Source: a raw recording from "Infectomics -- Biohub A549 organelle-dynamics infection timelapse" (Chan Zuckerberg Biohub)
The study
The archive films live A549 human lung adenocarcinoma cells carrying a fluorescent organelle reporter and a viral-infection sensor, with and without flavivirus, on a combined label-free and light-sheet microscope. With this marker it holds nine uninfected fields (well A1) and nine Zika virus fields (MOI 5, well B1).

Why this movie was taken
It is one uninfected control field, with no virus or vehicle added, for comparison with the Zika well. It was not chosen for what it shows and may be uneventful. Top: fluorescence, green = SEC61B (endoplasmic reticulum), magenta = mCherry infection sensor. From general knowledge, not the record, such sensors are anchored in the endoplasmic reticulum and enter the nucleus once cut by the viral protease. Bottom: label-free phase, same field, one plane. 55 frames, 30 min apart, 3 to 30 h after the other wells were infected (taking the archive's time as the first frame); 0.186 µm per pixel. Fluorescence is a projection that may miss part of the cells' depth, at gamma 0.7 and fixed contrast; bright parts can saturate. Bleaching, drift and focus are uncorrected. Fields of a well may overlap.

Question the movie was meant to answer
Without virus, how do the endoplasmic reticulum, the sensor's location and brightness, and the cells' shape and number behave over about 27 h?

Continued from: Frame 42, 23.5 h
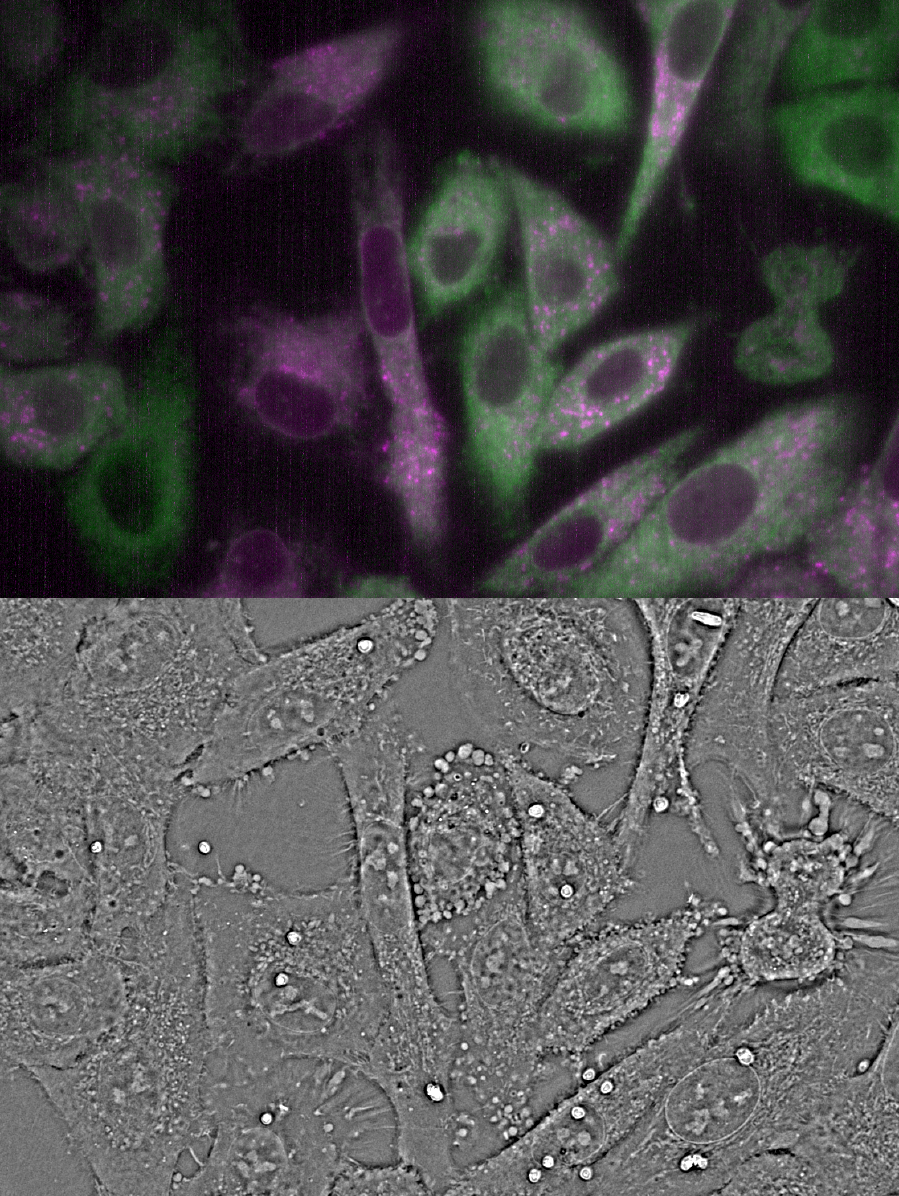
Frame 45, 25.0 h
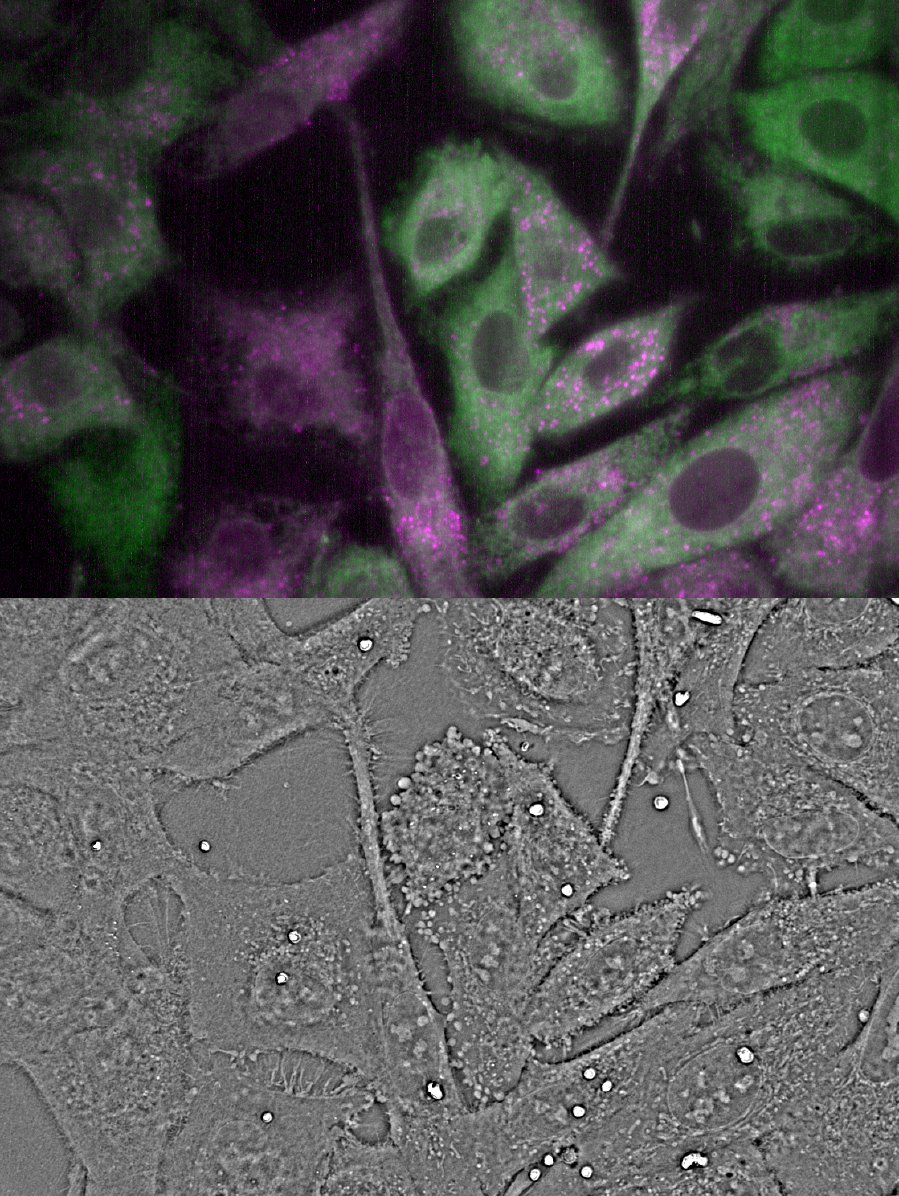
The divided cell with the constricted nucleus completes a viable division and returns to interphase shape within 30 min. By 24.0 h its blebs have gone, the upper daughter has flattened and the lower has stretched along its neighbour. A short strand in phase may be the intercellular bridge. Their ER-poor nuclei start small and narrow and enlarge by 25.0 h, probably through chromatin decondensation and nuclear import. At 24.5 h ER strands divide the upper one into unequal compartments, probably early-G1 lobing, though missegregation is possible, and the lower one is still folded at 25.0 h. This cannot settle whether the mother was binucleate, since two nuclei can share one spindle.

The low-SEC61B spindle cell now migrates: its nucleus advances by about its own length, puncta stay ahead, and the trailing process thins into a tail still touching the cell behind.

The oval cell's upper daughter keeps blebbing despite an intact nucleus, so its cortex has not settled. A small ER-free spot persists beside that nucleus, perhaps a vacuole or micronucleus.

SEC61B and mCherry both brighten and thin ER reappears across the field from 24.0 h, so the sharper puncta mostly reflect focus; no nucleus accumulates mCherry.

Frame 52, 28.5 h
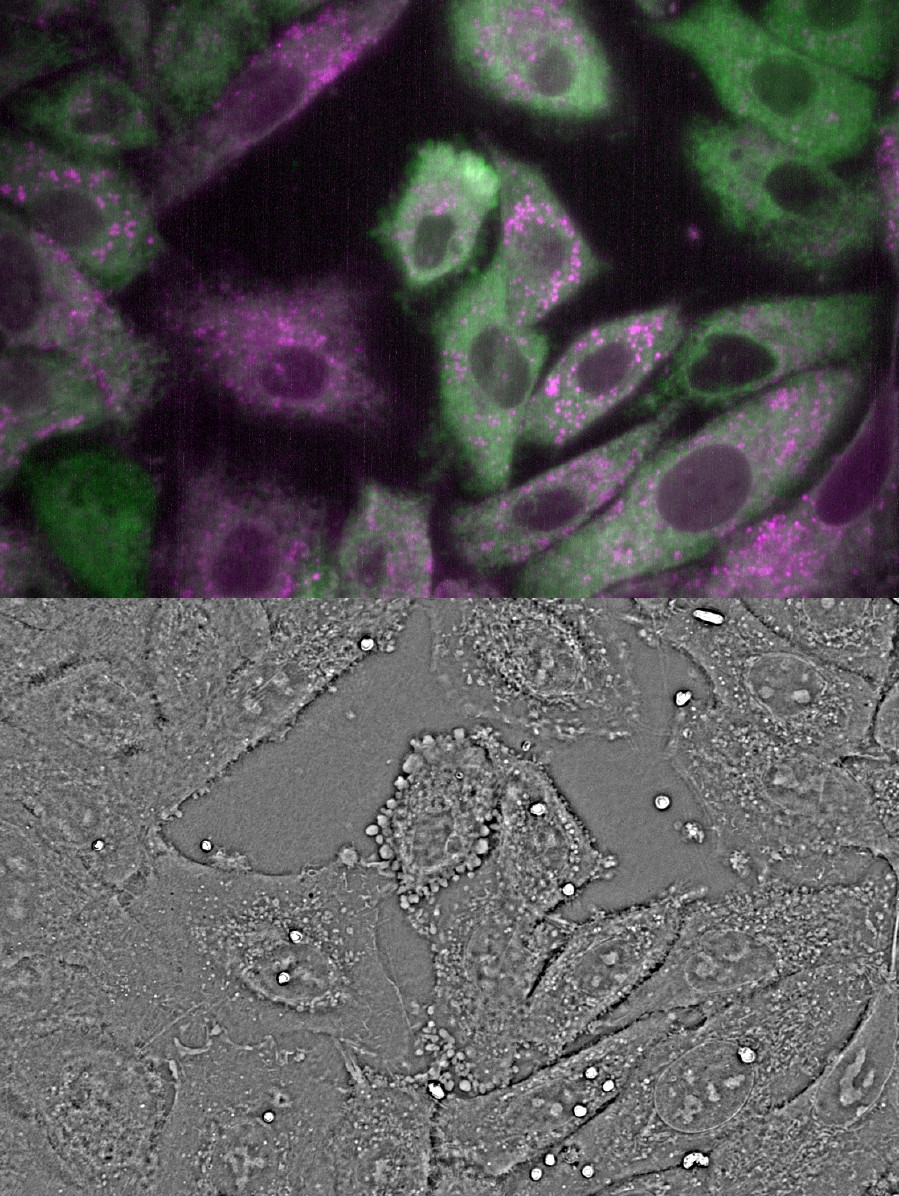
The low-SEC61B spindle cell completes its migration cycle. By 25.5 h its tail has let go of the cell behind and is shortening fast. The cell leaves the field by 27.5 h, so its loss from view is not death. Rear detachment probably needed contractility and adhesion turnover. A second thin process, touching the puncta-rich cell beside the blebbing daughter, withdraws by 26.0 h. Together these departures widen the bare substrate, while a moderate-SEC61B cell enters from below.

In the upper left, another cell divides. Its nucleus is intact at 26.5 h but gone by 27.0 h, when the cell is rounding around an ER-free patch, probably chromosomes. Phase shows two bodies at 28.0 h, and by 28.5 h both have flattened, one with a clear ER-rimmed nucleus.

The oval cell's upper daughter is still blebbing about seven hours after division, and its SEC61B-rich blebs now gather toward one end. Its nucleus stays intact, but prolonged cortical instability or stress is possible. Several ER-free spots appear beside it at 27.0 h, favouring vacuoles over one micronucleus.

Diffuse nuclear mCherry is clearer in the low-SEC61B cell left of the vacated space, but remains faint and fits the virus-free baseline.

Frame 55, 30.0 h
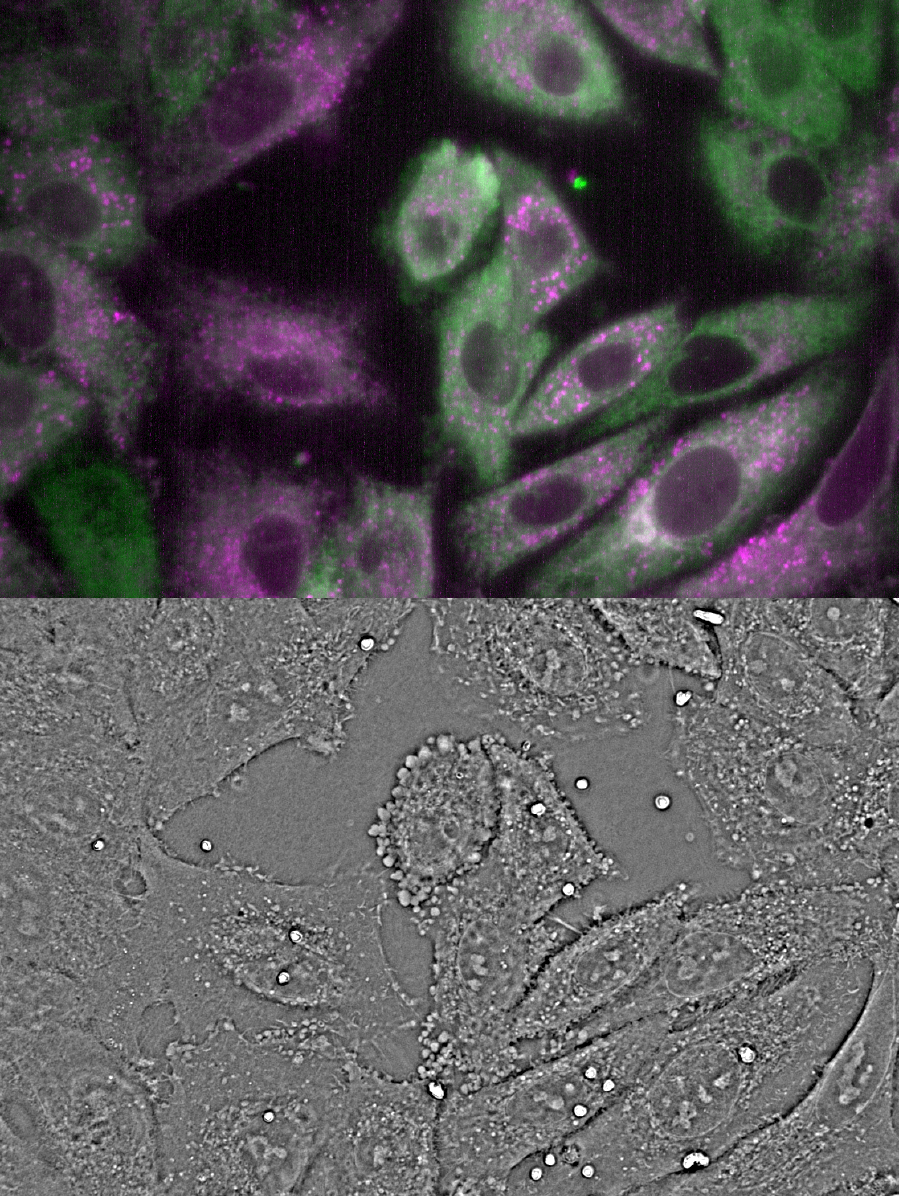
The large-nucleus cell gathers ER and sensor beside its nucleus. A diffuse SEC61B- and mCherry-rich patch appears by 29.0 h, at about twice the cell's typical SEC61B level, and condenses against the nucleus to nearly threefold by 30.0 h, with a small dark centre. Puncta draw toward the nucleus and the ER pulls back from the edges, though phase still shows a broad margin. Inward transport toward the centrosome would fit, perhaps before mitosis, as would ER stacking or protein accumulation around a vacuole. The nucleus stays smooth and gains no clear mCherry. Dengue infection also raises perinuclear ER signal (PMC9640912), so such a patch alone does not mean infection.

The oval cell's upper daughter is still blebbing more than eight hours after division, with an intact nucleus, so it is unsettled but not clearly dying. The upper-left spindle cell broadens and ruffles into the gap, while a puncta-bearing cell enters from above.

Over 27 h, this control divides repeatedly and remodels its ER, yet mCherry stays mainly punctate, with a diffuse nuclear pool that remains weak.

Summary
These A549 cells use ER as both protein-entry network and nuclear envelope, so SEC61B follows their spreading, migration and division. At 3 h the cells are spread and subconfluent, with ER dense around most nuclei. Until about 14 h, apart from one division (3.5–5 h), they mostly extend, retract and repolarise, and several protrusions toward bare substrate fail. From 14.5 h divisions become frequent: eight clear ones by 23.5 h, probably a few more at the field's edges, and another at 27–28.5 h. Cells lose the nuclear outline, round on retraction fibres, often bleb, split and respread, usually with ER-rimmed nuclei again within about 30–90 min. Lobes or septa in some new nuclei later disappear. One spindle cell migrates out of view by 27.5 h, its tail releasing from the cell behind. mCherry stays in cytoplasmic puncta, probably lysosomes, that regroup around nuclei and in processes and pass to daughters. A weaker diffuse pool in nuclei leaves one of them as it enters mitosis and is seen again in new daughters, so it may be largely soluble. By 30 h one cell holds a dense perinuclear ER and sensor patch.

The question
This movie answers partly. Location is clearest: mCherry remains mainly punctate, and its faint diffuse nuclear signal, present from 3 h, stays near 0.5–0.65 of the level just outside the nucleus in measurable cells, with no accumulation after mitosis. Two other uninfected fields of the well agree; in one Zika field this ratio reaches about 1 by 9–12 h and about 2 after 13 h. The ER stays a perinuclear network, broken only by mitosis. Apparent ER narrowing at 7–8 h and 11–12 h and its return at 8.5 h and after 24 h are largely focal, since other fields change together, and much of the shared early displacement is stage drift. Brightness is not answered cleanly. Field-mean SEC61B falls to about 40% of its start by 23 h and ends near 55%, whereas mCherry dips and ends about 24% above its start; the other two fields diverge in the same direction. Focus cannot explain that divergence, but SEC61B bleaching, sensor accumulation, division and cell turnover remain mixed. Many cells become narrower after dividing (21 and 30 h). Visible cells rise roughly from 17 to 22, counting partial ones, though migration also alters this number.

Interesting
1. The oval cell's upper daughter blebs from about 21.5 h to 30 h with an intact nucleus, while its sister flattens. Unequal inheritance of adhesions or persistent RhoA contractility could explain this. The blebbing is certain, the cause is not. ROCK inhibition, a caspase reporter and longer imaging would separate contractility from slow death.

2. One cell keeps a two-lobed or double nucleus for about 20 h, loses both profiles together by 23.0 h, and yields two daughters, each later with one main nucleus after temporary folds or compartments. A shared spindle is probable, but binucleation is unresolved. Three-dimensional imaging with lamin and histone markers, then chromosome counts in the daughters, would test it.

3. SEC61B and mCherry condense beside a smooth nucleus between 29 and 30 h without virus, SEC61B reaching nearly three times the cell's typical level. This could be ER stacking, protein accumulation or centrosomal gathering before mitosis. The patch is clear, though seen in one cell. Centrosome, lysosome and ER-stress markers, plus electron microscopy, would identify it and show whether it could mimic infection.

